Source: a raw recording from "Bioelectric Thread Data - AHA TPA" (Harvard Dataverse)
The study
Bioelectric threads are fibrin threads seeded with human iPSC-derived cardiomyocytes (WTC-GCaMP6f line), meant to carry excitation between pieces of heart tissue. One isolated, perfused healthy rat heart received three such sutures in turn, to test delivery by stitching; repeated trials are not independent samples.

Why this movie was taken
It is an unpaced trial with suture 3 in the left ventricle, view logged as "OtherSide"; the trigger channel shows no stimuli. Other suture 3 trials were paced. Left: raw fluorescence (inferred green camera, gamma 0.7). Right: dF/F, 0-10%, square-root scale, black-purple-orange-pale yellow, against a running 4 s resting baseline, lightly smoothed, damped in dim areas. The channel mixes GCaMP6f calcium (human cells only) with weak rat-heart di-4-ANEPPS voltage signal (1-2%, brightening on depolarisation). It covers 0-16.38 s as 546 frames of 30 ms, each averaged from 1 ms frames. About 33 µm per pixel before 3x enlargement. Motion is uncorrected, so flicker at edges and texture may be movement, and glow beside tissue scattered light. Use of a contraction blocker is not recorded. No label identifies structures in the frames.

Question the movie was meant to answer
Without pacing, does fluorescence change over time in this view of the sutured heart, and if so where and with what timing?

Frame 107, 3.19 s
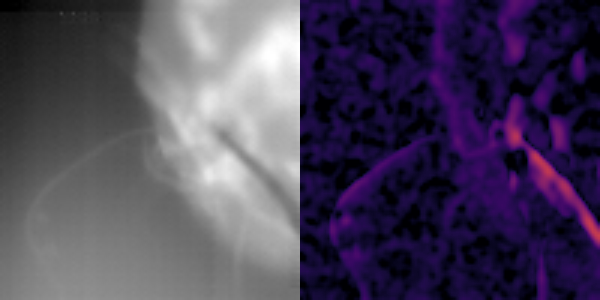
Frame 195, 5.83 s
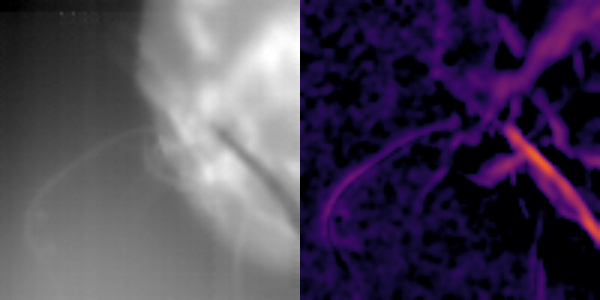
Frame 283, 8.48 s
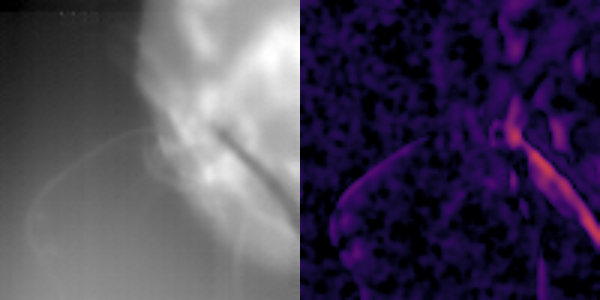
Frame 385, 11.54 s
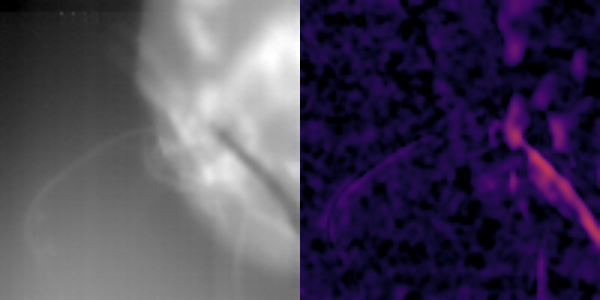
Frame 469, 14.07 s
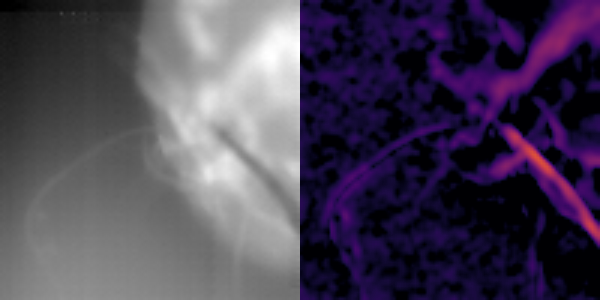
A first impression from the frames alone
A small spot keeps its own slow rhythm, about 20 per minute, inside a heart firing about 180 per minute. Seen: the spot rises by about 1% for about 0.7 s at 2.3, 5.2, 8.1, 11.0 and 14.3 s. It shows as a faint round patch against darkened muscle at 5.59, 8.48, 11.21 and 11.54 s, and it stays raised while posture reverses. Known: rat ventricular action potentials are far shorter, and only the human cells carry GCaMP6f. Inference: a small human cell cluster is probably firing spontaneously beside the entry site, neither captured by the heart nor capturing it. If so, human cells survived stitching but were electrically isolated in this trial. A bright speck moving slowly in and out of register is the main alternative.

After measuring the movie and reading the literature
Stitched-in spot flashes slowly, ignoring the heartbeat
In all three same-view recordings of one rat heart stitched with a thread of human heart cells, a spot about a tenth of a millimetre wide brightened for about 0.7 s every 3 s while the heart contracted about 160-190 times a minute, as would be expected of a surviving human cell clump that the heart does not drive, although the cells in the spot were not identified.

What could not be tested comes first. There is no voltage channel, ECG, histology, pre-suture recording or pacing in this view, and every movie comes from one heart. The flashing is measured; who the cells are and why they are uncoupled is inferred.

The heart contracts hard, and raw brightness at the spot mostly follows that motion. After registering each frame to the local tissue, dividing the spot by its surrounding ring and removing what the shift explains, the spot rises 15 times, five in each of three same-view movies. None of the 12 neighbouring control traces shows an event. Each event is about 1%, about 0.7 s long, in a spot about 130 µm across. Regressing out motion shared by the rest of the tissue gives the same five events in 029, though it passed only three in 028. Among 6,782 other bright pixels none exceeds an eighth of the spot's response, and injected 1% bumps were recovered at all nine sites.

Processing is unlikely to have made this. The traces come from the raw panel, not from the running-baseline dF/F. A moving speck should leave a dark partner, and there is none. The spot shifts with the tissue between movies. Averaging to 30 ms, and perhaps 60 ms, can blur the rise but cannot create 3 s repeats at one site.

The likeliest biology is a surviving clump of human cardiomyocytes firing spontaneously. Only human cells carry the calcium reporter, and 0.7 s events at 17-21 per minute are unlike rat ventricle contracting 158-192 times a minute. The heart plainly does not drive it beat for beat. Subtler influence is unresolved: one phase test gave p=0.03, the better one p=0.09, and cycle strength at onset differed in opposite directions in two movies. That the clump does not drive the heart rests only on contraction timing.

A second focus, by the thread loop outside the heart, flashed twice in each of three movies, every 5.5-8 s, uncorrelated with the first; none of its 12 controls did. Two clocks suggest two separate islands. The record mentions cells sheared during suturing, a plausible but untested cause.

Grafts uncoupled from the host and from each other are known in guinea pig (PMC7523067), and slow uncoupled patches in rat (PMC4498815). Human cells on cultured fibrin threads beat about three times faster (PMC6004416). What remains new is the setting: a seeded suture in an isolated heart. A red-channel trace and capture test would settle most of the doubt.

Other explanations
1. Bright speck moving in and out of register: registration keeps 15 of 15 events, no negative partner, 0 events at 12 control site-traces. About 2%.

2. Slow posture change (jumps at about 5.5 and 13.8 s in 029): wide-field, different timing, removed by regression. About 1%.

3. Rat signal (injured focus or Purkinje tissue seen through di-4-ANEPPS): 0.7 s at 17-21 per min in about 130 µm is unlike rat muscle, and a second focus lies outside the heart; not excluded without the red channel. About 6%.

4. Periodic droplet, bubble or leak: fixed tissue site and stereotyped course, with a second site on another period; not formally excluded. About 4%.

5. Human non-myocytes (the record says threads contain 5% cardiac fibroblasts; whether they carry GCaMP6f is not stated). About 2%.

6. Human clump weakly entrained by the heart at a high ratio: phase p about 0.1, 7-12 detected contraction peaks between fitted onsets, inconsistent cycle effects; not excluded. About 5%, counted within the main explanation.

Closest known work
Nearest: PMC7523067 (opened, passages read), guinea pig hearts with GCaMP3 hESC-cardiomyocyte grafts at 2 weeks. Same: graft regions uncoupled from the host and from each other, with spontaneous periodicity that fluctuates. It also says lipophilic dyes such as di-4-ANEPPS label host but not graft. Differs: species, cells engrafted for weeks, no suture.

PMC4498815 (opened, passages read): hESC-cardiomyocyte GCaMP3 patches on rat hearts at 4 weeks, Langendorff. Same: 6 of 6 detected patches slower than and uncoupled from the host; one had distinct sub-regions. Differs: 68 per min, large patches, BDM-arrested; intramyocardial grafts all coupled.

PMC6004416 (opened, passages read): human PSC-cardiomyocytes on fibrin microthreads beat at 0.84-1.03 Hz in culture; no heart delivery; about three times faster than here.

PMC5003011 (opened, passages read): fibrin sutures with hMSCs in infarcted rat heart; no cardiomyocyte activity in the passages read.

PMC13382989 (abstract only): review of host-graft coupling.

Left as new: the same behaviour on an isolated heart that received a cardiomyocyte-seeded suture, at two compact sites, in 3 movies of one heart.

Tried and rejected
- Phase locking to the heartbeat: threshold onsets gave p=0.03 (9 events); fitted onsets gave p=0.09 (13 events) and p=0.10 against injected events. Not established.
- Heart cycle at onset: longer and weaker in 029, stronger motion in 028, neither in 030; 15 tests, near-periodic events. Not established.
- Third bright bump (x19, y82): irregular, motion-dominated; 0 events by registration in 3 movies. Not counted.
- Front-view or paced movies: no clear compact autonomous spot; residuals follow edges, electrode and a broad arc.
- Duplicate frames: about 273 distinct frames were stated, but no consecutive pair is identical in the decoded frames; true time resolution may be about 60 ms, so the 0.27 s rise is an upper estimate.
- First registration attempt failed on a tool argument.
- Raw 1 ms frames and red camera not available.

